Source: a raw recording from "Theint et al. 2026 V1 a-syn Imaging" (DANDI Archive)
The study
Lewy body dementias involve alpha-synuclein aggregates in cortical neurons and impaired visual perception. The authors inject primary visual cortex (V1) of Thy1-jRGECO1a mice with alpha-synuclein pre-formed fibrils, which seed aggregates, or a control solution, and image the awake mice through a cranial window over the following months.

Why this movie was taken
It is one of many recordings, collected to compare spontaneous and visually evoked activity; it was not chosen for what it shows and may be uneventful. Mouse 123, awake and head-fixed, faces a black screen 4 months after injection; the file does not say which injection it got. Upper layers of V1, depth not given. jRGECO1a is a red calcium indicator that brightens in neurons and their processes when they fire; aggregates are not reported. Left: fluorescence. Right: the same field as dF/F against each pixel's 30th percentile in this clip, 0% (black) to +65% (white); faint flickering grain is photon noise. Pixels 1.1 µm. 150 frames, 0 to 59.6 s, each averaging 4 raw frames taken at 10 Hz (0.4 s per frame), an excerpt of a longer recording. Rigidly aligned; motion in depth remains; bleaching uncorrected. The picture may be rotated or mirrored.

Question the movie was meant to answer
Which cells or processes, if any, change in brightness without a visual stimulus, and when, where and how strongly?

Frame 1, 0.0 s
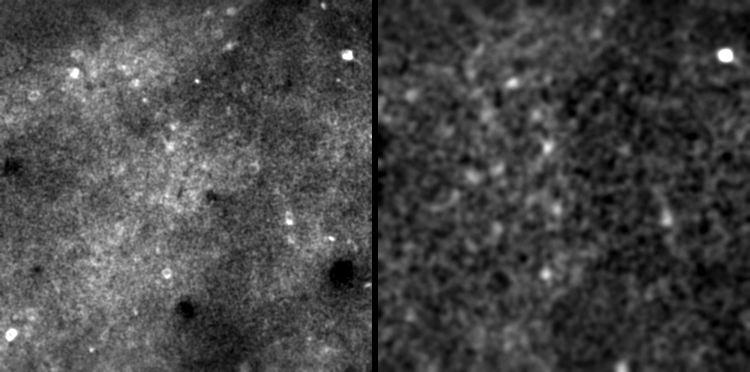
Excitatory neurons of upper-layer V1 carry jRGECO1a here, embedded in a dense neuropil of dendrites and axons. Spikes open voltage-gated calcium channels, and the sensor brightens within tens of milliseconds; in Thy1-jRGECO1a mice its signal halves in only about 110 to 180 ms after a response (PMC6181368), so each 0.4 s frame reports roughly the spiking of that moment. Even facing a black screen, awake V1 is driven by recurrent cortical input, neuromodulators and locomotor or arousal state; the clip probes this ongoing activity. In other work, fibril-seeded pathology raised spontaneous activity in somatosensory cortex (PMC8643497), but this mouse's injection is unknown and the channel does not report aggregates.

At the start, activity is sparse. One neuron, near a corner of the field, is far above its own baseline, saturating the dF/F scale, so it has probably just fired a burst. A few small spots, either somata or processes, are moderately raised, to about +50%, and the neuropil around the left-hand group is slightly elevated, perhaps from shared subthreshold or axonal input. Another neuron, near the opposite corner, is bright in raw fluorescence yet flat in dF/F: it has high resting signal, from expression or calcium, without a transient. Ring-shaped somata show sensor excluded from nuclei, and the round dark gaps are probably blood vessels.

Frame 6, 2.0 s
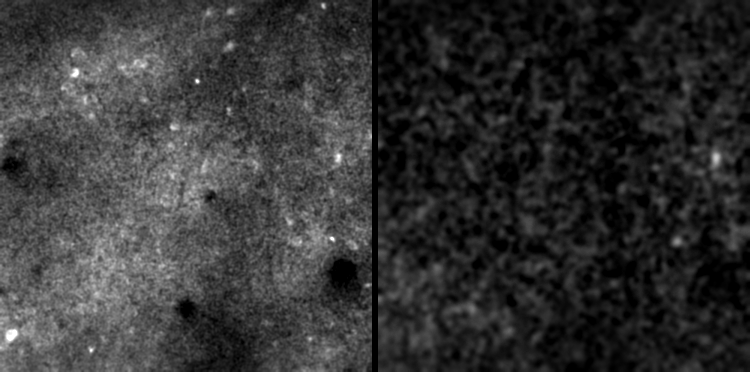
Excitatory neurons are firing one after another in brief, staggered bursts rather than together. The corner neuron's transient falls stepwise, still about half of full scale at 1.2 s and gone by 2.0 s, a decline slower than the sensor's own decay, so its spiking probably tapered off. As it fades, a second neuron in the same upper part of the field rises to about +45% at 0.4 s, is at or near the top of the scale at 0.8 and 1.2 s, and is gone by 2.0 s. A ring-shaped soma near the large dark vessel peaks by 0.4 s, while one above and left of the central gap stays near +50% through 1.2 s. Another, near the opposite corner, peaks at 1.2 s, probably with only a few spikes. By 2.0 s a different soma on the vessel's side is moderately active.

The neuropil halves its excess at 2.0 s across most of the field, dropping mainly in the last 0.4 s. That supports the earlier suspicion of raised background input, perhaps a shared drive fading, but a small depth shift could contribute. The streak at 1.6 s may be a dendrite.

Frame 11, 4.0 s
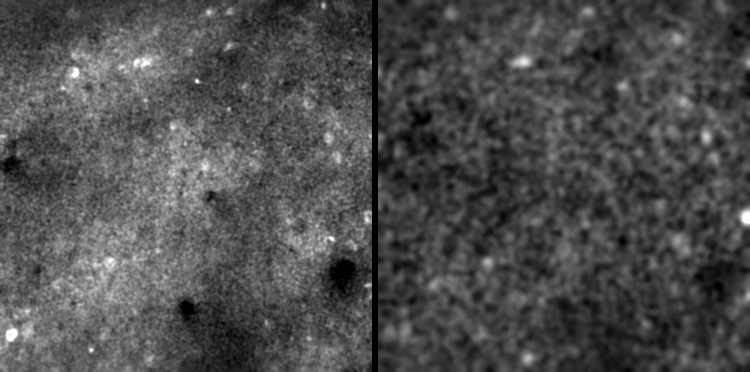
Firing passes between individual neurons on the large vessel's side, still in brief, staggered bursts. The soma active at 2.0 s saturates the scale at 2.4 s, is fading by 2.8 s and is near baseline at 3.2 s. A faint haze beside it at its peak could be a dendrite or local neuropil. A close neighbour, faintly raised before, saturates at 3.6 s and is still near +45% at 4.0 s, so it probably fires across both frames, while a cell at the field edge starts rising at 3.6 s and saturates at 4.0 s. This order might reflect shared local input, but three cells cannot show that one drives the next.

At 4.0 s a soma in the upper-left group also rises to about +50%, with several weaker spots scattered across the field. The neuropil rises by 2.8 s, dips at 3.2 s and is higher again by 4.0 s, so the earlier drop was not a lasting fade. Fluctuating shared input would fit, though small depth motion may contribute.

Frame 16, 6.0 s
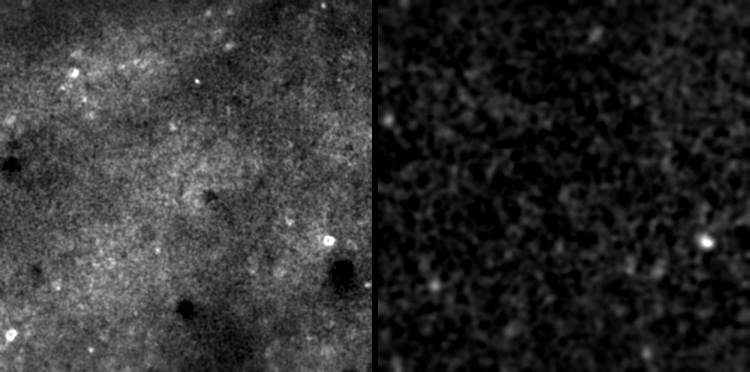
Excitatory neurons keep firing in brief, scattered bursts, but the soma beside the large vessel shows a longer build-up. It rises at 5.2 s, strengthens at 5.6 s and is brightest at 6.0 s as a clear ring, consistent with spikes continuing and accelerating across frames, because this sensor would fade between frames if they stopped. A compact bright spot at its side is present throughout without a transient.

In the upper-left group, the earlier active spot dims at 4.4 s, then brightens again at 4.8 s with a close neighbour, and both fade by 6.0 s. Shared input could explain this pairing, as could two processes of one cell. A lower-left soma saturates at 5.6 s and is half faded by 6.0 s.

The edge cell falls from saturation to near baseline by 4.4 s; a halving time of 110 to 180 ms (PMC6181368) allows that within one frame once spiking stops. Neuropil fluctuates and is lowest at 6.0 s, when the vessel-side soma peaks: this burst does not accompany a field-wide rise.

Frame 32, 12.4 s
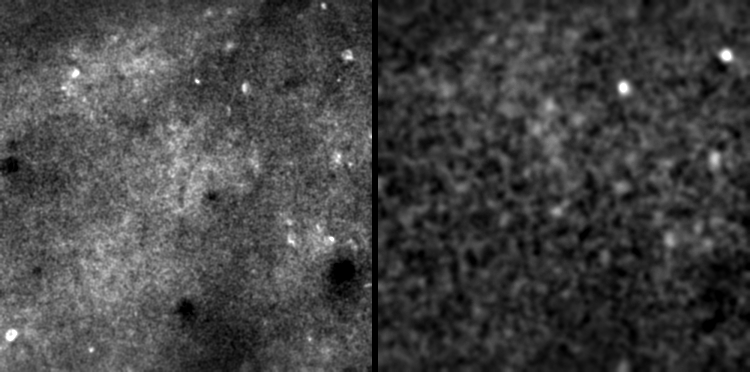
Cortical firing passes between single strong bursts, sinks into a lull and then returns as two neurons fire together with a raised background. The vessel-side soma is back to baseline by 7.2 s. Meanwhile one soma against the central gap saturates at 6.4 s, another on the gap's far side and one at the lower-left edge saturate together at 6.8 s, and a lower-centre soma reaches about +50% at 7.2 s. An upper neuron saturates for a single frame at 8.0 s. By 9.2 s nearly every cell is quiet and the neuropil is at its floor; it recovers partly on the large vessel's side by 9.6 s, then sinks again by 11.6 s.

Two somata beside the central gap rise moderately together at 11.2 s. At 12.0 s the upper neuron and the corner neuron of the first second rise together, and both saturate at 12.4 s, so some cells burst repeatedly. A third soma reaches about +50%, and neuropil brightens across most of the field. Shared recurrent or arousal-related drive would fit.

From 8.0 to 8.8 s neuropil is raised in the upper left and dark on the vessel's side, and at 9.6 s the pattern reverses, which suggests regional input, though tilting tissue is not excluded.

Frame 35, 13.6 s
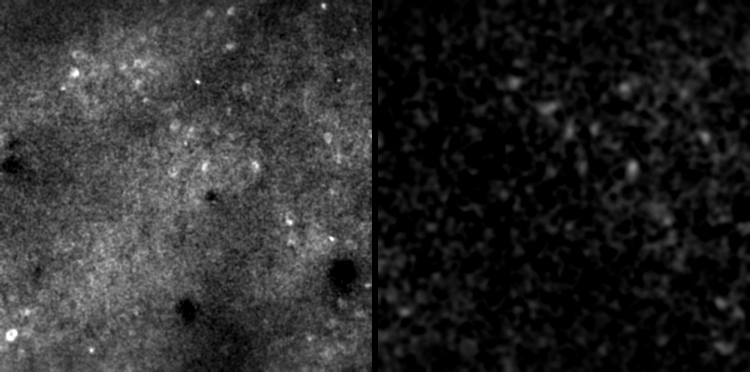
The shared episode ends, and its two neurons stop at different times. The corner neuron is down to about +40% by 12.8 s and near baseline at 13.2 s, while the upper neuron stays saturated at 12.8 s, is still near the top of the scale at 13.2 s and is nearly at baseline by 13.6 s. The upper neuron therefore probably fired about 0.4 to 0.8 s longer, its calcium clearing only once spiking stopped. A few somata in the upper-centre group are moderately raised at 13.2 s, and the two beside the central gap are weakly raised, none strongly.

The neuropil stays raised through 12.8 s, falls first on the large vessel's side and in the lower field by 13.2 s, and is near its floor everywhere by 13.6 s. As it falls, the somata around the central gap stand out more in raw fluorescence. A dimmer background and their own weak rise can account for this, so the episode still fits shared drive that fades region by region; a small depth shift may add to it, since movement and arousal often coincide in awake mice.

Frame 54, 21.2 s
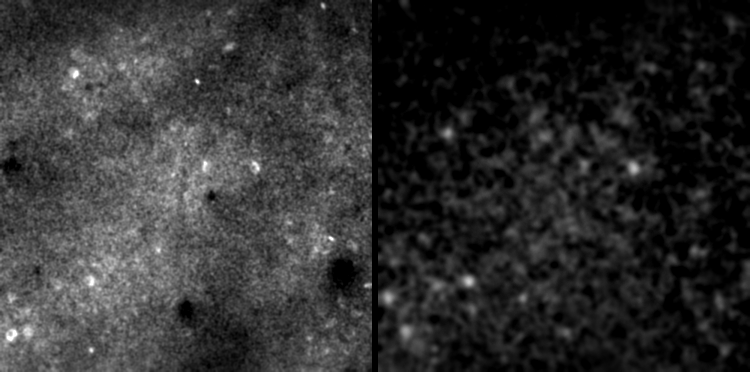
Excitatory neurons return to scattered firing, with different cells active at each moment. One soma beside the central gap, weakly raised at 13.6 s, climbs at 14.4 s, saturates the scale at 14.8 and 15.2 s as a filled spot, and is still well raised at 15.6 s before falling near baseline by 16.0 s: a burst of more than a second. Its partner across the gap joins moderately at 15.2 s. Neuropil rises with the onset but is near its floor by 15.6 s, while the burst persists.

A soma on the large vessel's side is strong at 14.0 s, another is active at 16.0 s, and one nearer the field edge saturates at 17.6 s. The corner neuron fires again near 17 and 19.2 s, and the gap soma at 18.4 s. At 18.8 s several somata in the upper-left group and one beside the high-resting neuron brighten together over slightly raised neuropil, consistent with shared drive.

Neuropil then collapses across the whole field at 20.4 to 20.8 s and rebounds by 21.2 s, mainly in the centre and lower field. There lower-left somata are active and both gap somata are again raised, so this pair may share input. The high-resting neuron stays flat.

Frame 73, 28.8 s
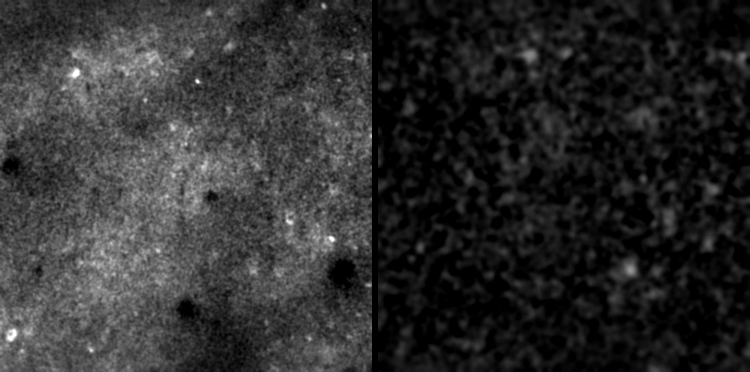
Neighbouring excitatory neurons take turns in the upper-left group, then the two cells beside the central gap fire together while the field is quiet. The corner neuron saturates at 21.6 s and fades by 22.4 s. At 23.6 s one upper-left soma and another on the large vessel's side are bright, and both are near baseline by 24.8 s. A close neighbour of the upper-left soma is weak at 23.6 s, near +50% at 24.8 s and still raised at 26.4 s, and another upper-left cell saturates briefly at 25.2 s. Different time courses favour separate cells sharing local input over parts of one cell.

Neuropil is mainly raised in the upper and left field, drops to its floor for one frame at 26.0 s, rebounds at 26.4 s and stays at the floor from 26.8 to 27.6 s. In that quiet the farther gap soma saturates at 27.2 s with its neighbour near +40%, and remains strong at 27.6 s; a soma below the large vessel rises weakly with them. Such a burst needs no field-wide rise, and joint activity of separate somata suggests shared input. Both gap cells are faint at 28.8 s. Left of the large vessel, one small soma is raised at 26.4 s and an adjacent one at 28.4 to 28.8 s.

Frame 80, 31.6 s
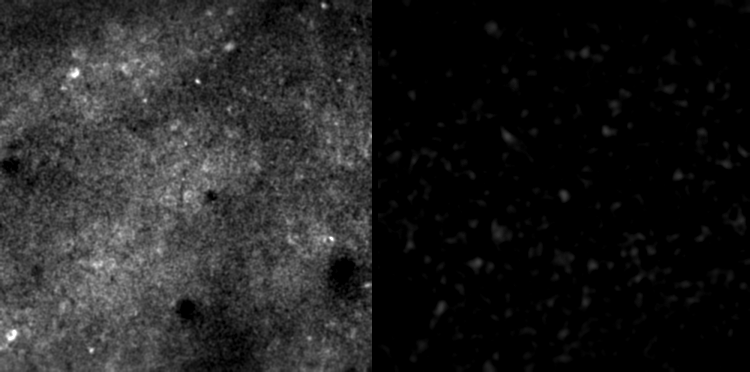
Firing shifts from single neurons to the upper-left group, then the whole field drops abruptly. A soma far above the large vessel is bright at 29.2 s and near baseline at 29.6 s, when a different cell just above it lights up; each burst is brief. In the upper-left group, two nearby somata are clearly raised at 30.4 s. One is gone by 30.8 s while the other saturates, and a third, farther left, rises moderately. These separate time courses again suggest different cells, perhaps sharing local input, while most of the opposite side stays quiet.

The saturated soma leaves only a faint remnant at 31.2 s, as expected if spiking stops, since the signal can halve in under 0.2 s. Neuropil rises again at 31.2 s, mainly on the left, then sinks to its floor everywhere by 31.6 s, though not as deeply as in some earlier dips. The somata beside the central gap show no brightening or sharper outline, and compact bright spots keep their brightness. A sudden fading of activity in axons and dendrites therefore explains this drop better than a shift in depth, though a small shift may add to it.

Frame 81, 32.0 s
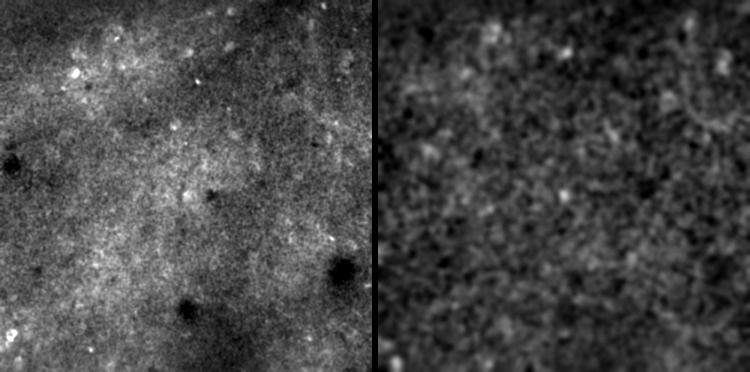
The neuropil rises across the whole field within one frame, more likely because many axons and dendrites become active at once than because the tissue moves. Diffuse fluorescence climbs by about a fifth, yet compact bright spots, which a depth shift or a change in excitation light should affect strongly, stay within about 10% of their brightness at 31.6 s. Neuropil blends processes over a depth larger than the focal slice, so a few micrometres of movement should change its mean only a little. Movement or arousal of the awake mouse could bring such input, with some tissue motion alongside; neither was measured in this clip.

Above this background, a soma against the central gap rises to nearly +50%, and an upper cell and a soma beside the high-resting neuron are moderately raised. None saturates, and part of each gain matches the neuropil's, so they may be firing only weakly. The two gap-flanking somata do not join in.

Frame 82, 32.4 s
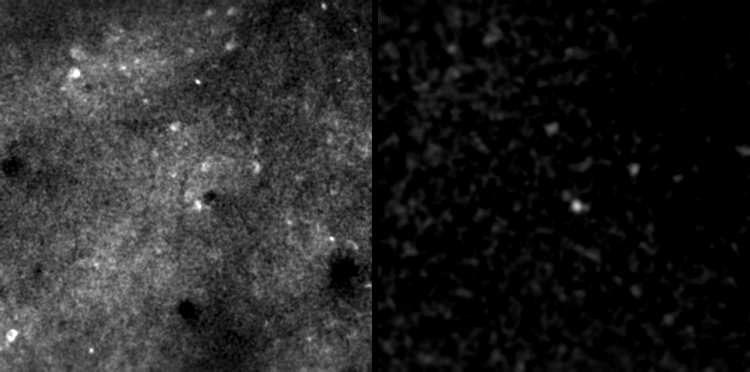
The field-wide rise lasts a single frame, and neuropil activity is back near its floor, most completely on the large vessel's side. So fast a fall is within reach of this sensor, whose signal halves in about 110 to 180 ms in these mice (PMC6181368), so shared input that stops abruptly can explain it. Compact bright spots are again as bright as at 31.6 s, which argues against a large shift in depth, although a slight tilt could shape the uneven fall.

Beside the gap, the spot active at 32.0 s dims to a weak remnant and a brighter one appears about one cell diameter away. The two are probably neighbouring cells, the second firing as the first stops, because the new spot stands well above a dark background. The two somata flanking the gap also gain brightness together, the farther one more, so both have probably begun to fire weakly while the neuropil is low. The upper-left group is weak.

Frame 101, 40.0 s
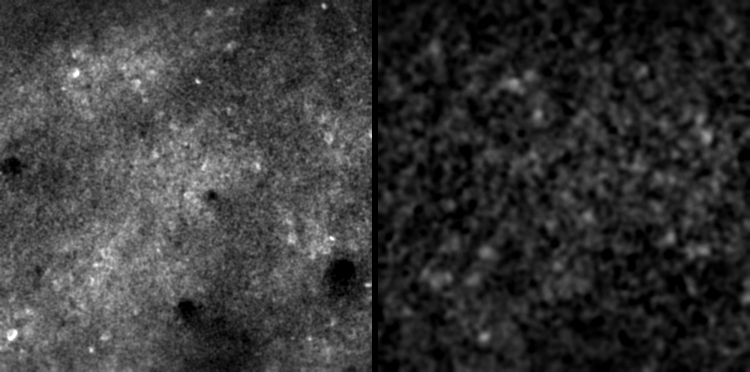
Two excitatory neurons beside the central gap fire strongly while the rest of the field is quiet. After a smaller joint rise at 32.8 s, the farther one saturates dF/F at 38.8 and 39.2 s with its neighbour near +45 and +40%, and both have faded by 40.0 s. They rise within the same 0.4 s frame, and a soma below the large vessel rises with them, repeating the group seen at 27.2 s. Joint firing driven by shared input therefore explains this better than coincidence or refocusing, which would alter many other structures too.

Before that, somata are almost silent at 33.6 and 36.0 s. A spot touching the high-resting neuron brightens at 34.8 s, but that neuron's own body stays flat, so this is probably a neighbouring cell or process. At 37.6 s one upper-left neuron is strong, with weaker partners elsewhere.

Neuropil is low at 33.2 to 34.4 s, dips deeply at 35.2 s and reaches its lowest level so far at 38.0 s, with partial recoveries between and a broad rise by 40.0 s. Compact bright spots stay steady through the deep dips, so these are more likely real lulls in axonal and dendritic activity than motion.

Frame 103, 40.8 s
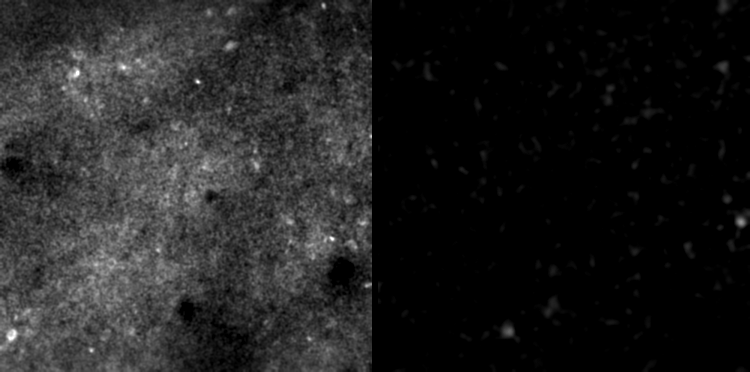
The neuropil sinks from a broad rise to its floor in two steps over 0.8 s, halfway by 40.4 s and nearly everywhere by 40.8 s. This is slower than the sensor's own decay, so activity in axons and dendrites probably tapers off rather than stopping at once. Compact bright spots hold their brightness, and the two gap somata, active a second earlier, stay near their resting level, so a shift in depth is not needed to explain the fall.

Somatic firing is sparse throughout. The weakly raised upper-left and lower-left cells of 40.0 s fade with the background, so most were probably never bursting. At 40.8 s only two spots stand clearly above it, both moderately: one at the field edge above the large vessel, and one in the lower field, beside a different spot that was raised at 40.0 s. Each may be a neuron firing a few spikes.

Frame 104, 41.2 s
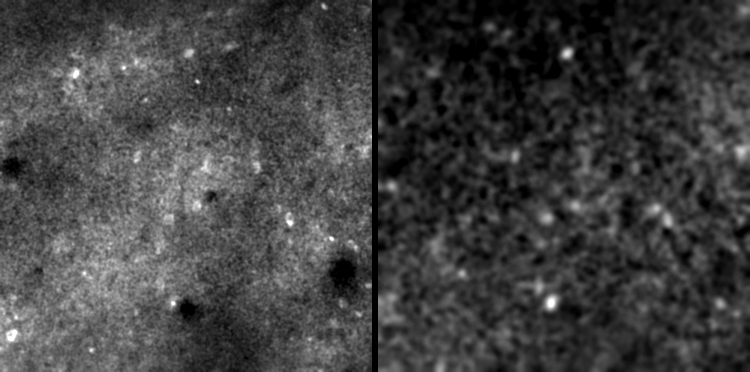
Neuropil activity surges from its floor within one frame, most on the large vessel's side and in the lower field and least in the upper-left, as if a shared but regionally uneven input had arrived. Diffuse fluorescence rises by nearly a fifth. Compact bright spots dim by about 10% at the same moment, so a small depth shift may accompany the surge, as it would if the mouse moved, but it is too small and in the wrong direction to explain the rise itself.

Two somata stand out. One against the smaller lower vessel is nearly at the top of the scale, having been only faint at 40.8 s, and an upper one reaches about +50%; each has probably started a burst, with refocusing perhaps adding to it. The soma above the large vessel and a close partner rise moderately, as do cells near the gap. Both spots raised at 40.8 s are gone within one frame, which fits a few spikes and this sensor's fast decay as well as refocusing.

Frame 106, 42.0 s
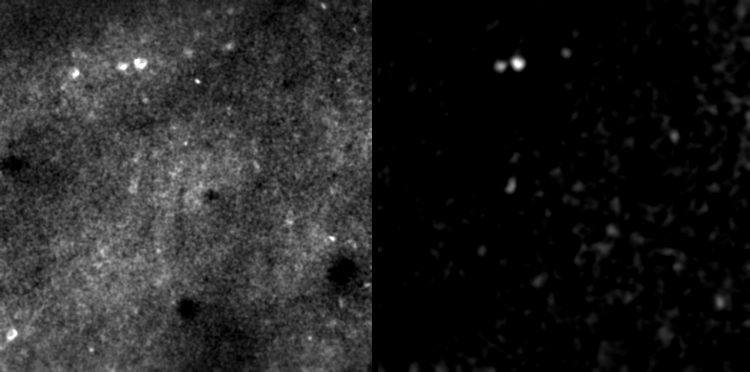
Two neighbouring excitatory neurons of the upper-left group fire a burst while the tissue around them dims. Both light up at 41.6 s, one saturating dF/F, and that one is still near saturation at 42.0 s while its partner is moderate. Their signals outlast a neuropil fall to the floor, so continued spiking explains them best; shared local input could pair them.

The compact upper neuron peaks at the top of the scale at 41.6 s and is a weak remnant by 42.0 s. A soma between the upper-left group and the central gap, faint at 41.2 s, reaches about +50% at 41.6 s and is gone a frame later. The spot against the lower vessel has already lost half its signal by 41.6 s. All three falls are within the speed of this sensor once spiking stops.

Neuropil falls first in the upper-left, where the pair is firing, and remains weakly raised on the large vessel's side, the reverse of 32.4 s. Compact bright spots are back at their usual brightness, so shared input fading region by region is the simpler reading, though tilting tissue cannot be excluded.

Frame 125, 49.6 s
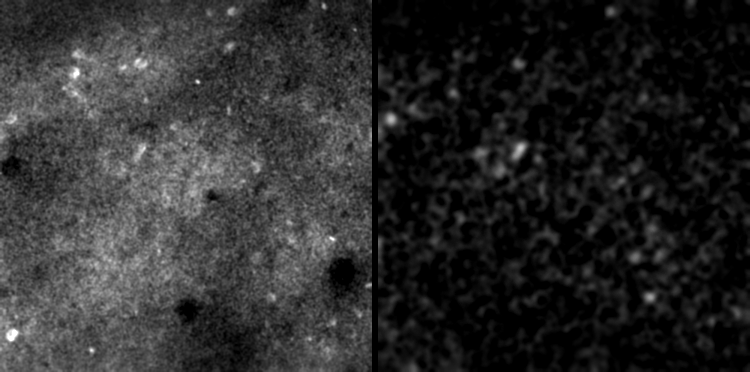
Cortical activity drops to near silence, then returns as scattered firing that peaks with many neurons active together. The upper-left burst continues at 42.4 s and is over by 43.2 s, with neuropil at its floor throughout. One of the pair rises again several times, as at 44.0 s, perhaps from a few spikes.

Neuropil recovers only partly by 44.4 s. A soma left of the central gap is strong at 44.8 s and saturates at 45.2 s, when another above the large vessel also fires, and a cell between the two lower vessels reaches about +50% at 45.6 s. After a dip at 46.4 to 47.2 s, several cells fire together at 48.0 s: the left spot, one above the vessel, one at the edge and one between the lower vessels, which saturates at 48.8 s. Lower-left and lower-border somata peak at 48.4 s. Neuropil rises mainly on the vessel's side and lower down, which fits shared regional input. However, the fine texture of the background changes lastingly between about 41 and 46 s, so a slow drift in depth has probably brought some newly active cells into focus.

By 49.6 s most have faded. An elongated spot above and left of the gap and one soma at the left edge remain moderately raised; the high-resting neuron stays flat.

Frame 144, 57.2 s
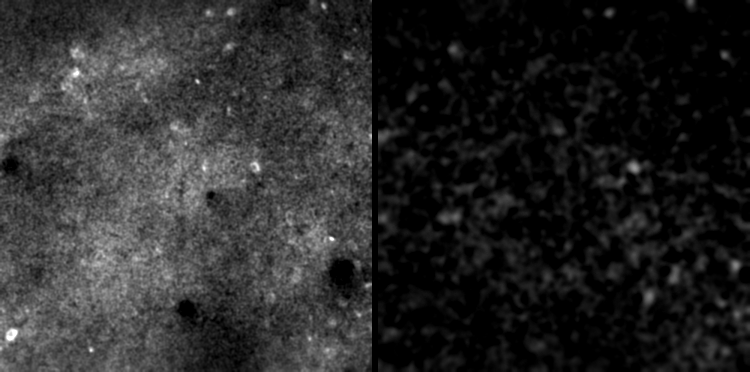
Excitatory neurons keep firing in brief bursts that few cells share. The elongated spot brightens again at 50.0 s and fades by 50.8 s. One upper neuron is strong at 51.2 and 51.6 s; at 51.6 s the corner neuron and a soma left of the central gap join it, over broadly raised neuropil. At 52.0 s nearly the whole field is at its floor, and only a soma above the large vessel stands out. At 53.2 s a neuron far above that vessel saturates with a weaker neighbour.

At 53.6 s neuropil returns mainly on the left, together with several spots above and left of the central gap and two lower-left somata, which fits regional shared input or tilting tissue. One of these somata lies close to the high-resting neuron, on the opposite side from the spot of 34.8 s, so at least two neighbours of that neuron are active while it stays flat.

Two upper neurons brighten clearly at 56.0 s, and the corner neuron saturates at 56.8 s; all are gone by 57.2 s. A faint streak beside the upper-left group may be a dendrite. At 57.2 s the farther gap soma rises moderately while upper neuropil falls, probably the first spikes of a burst.

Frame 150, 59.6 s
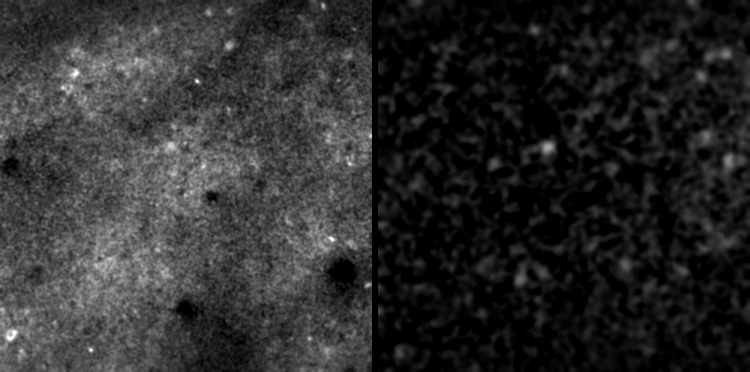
The two excitatory neurons beside the central gap fire together again, the farther one in a sustained burst. It saturates dF/F from 57.6 through 58.4 s, fades at 58.8 s and is a weak remnant by 59.2 s, while its neighbour rises moderately at 57.6 and 58.0 s and has faded by 58.8 s. Weak rises below the large vessel accompany them, as at 27.2 and 38.8 s. Three repeats of this grouping make shared input or a small ensemble more likely than coincidence, and because few other structures change, refocusing is a poor explanation. Ensembles of coactive neurons are known in mouse visual cortex without visual patterns (PMC8376248).

Neuropil sinks to its floor during the burst, so no field-wide rise accompanies it, and local drive may be enough to recruit these cells. From 59.2 s neuropil partly recovers, and a ring-shaped upper cell and a spot above and left of the gap become moderately active, the latter to the end.

Without a stimulus, then, sparse neurons burst briefly, some repeatedly in the same small groups. Neuropil rises and falls with its own timing, probably reflecting shared input, although a contribution from motion is not excluded.

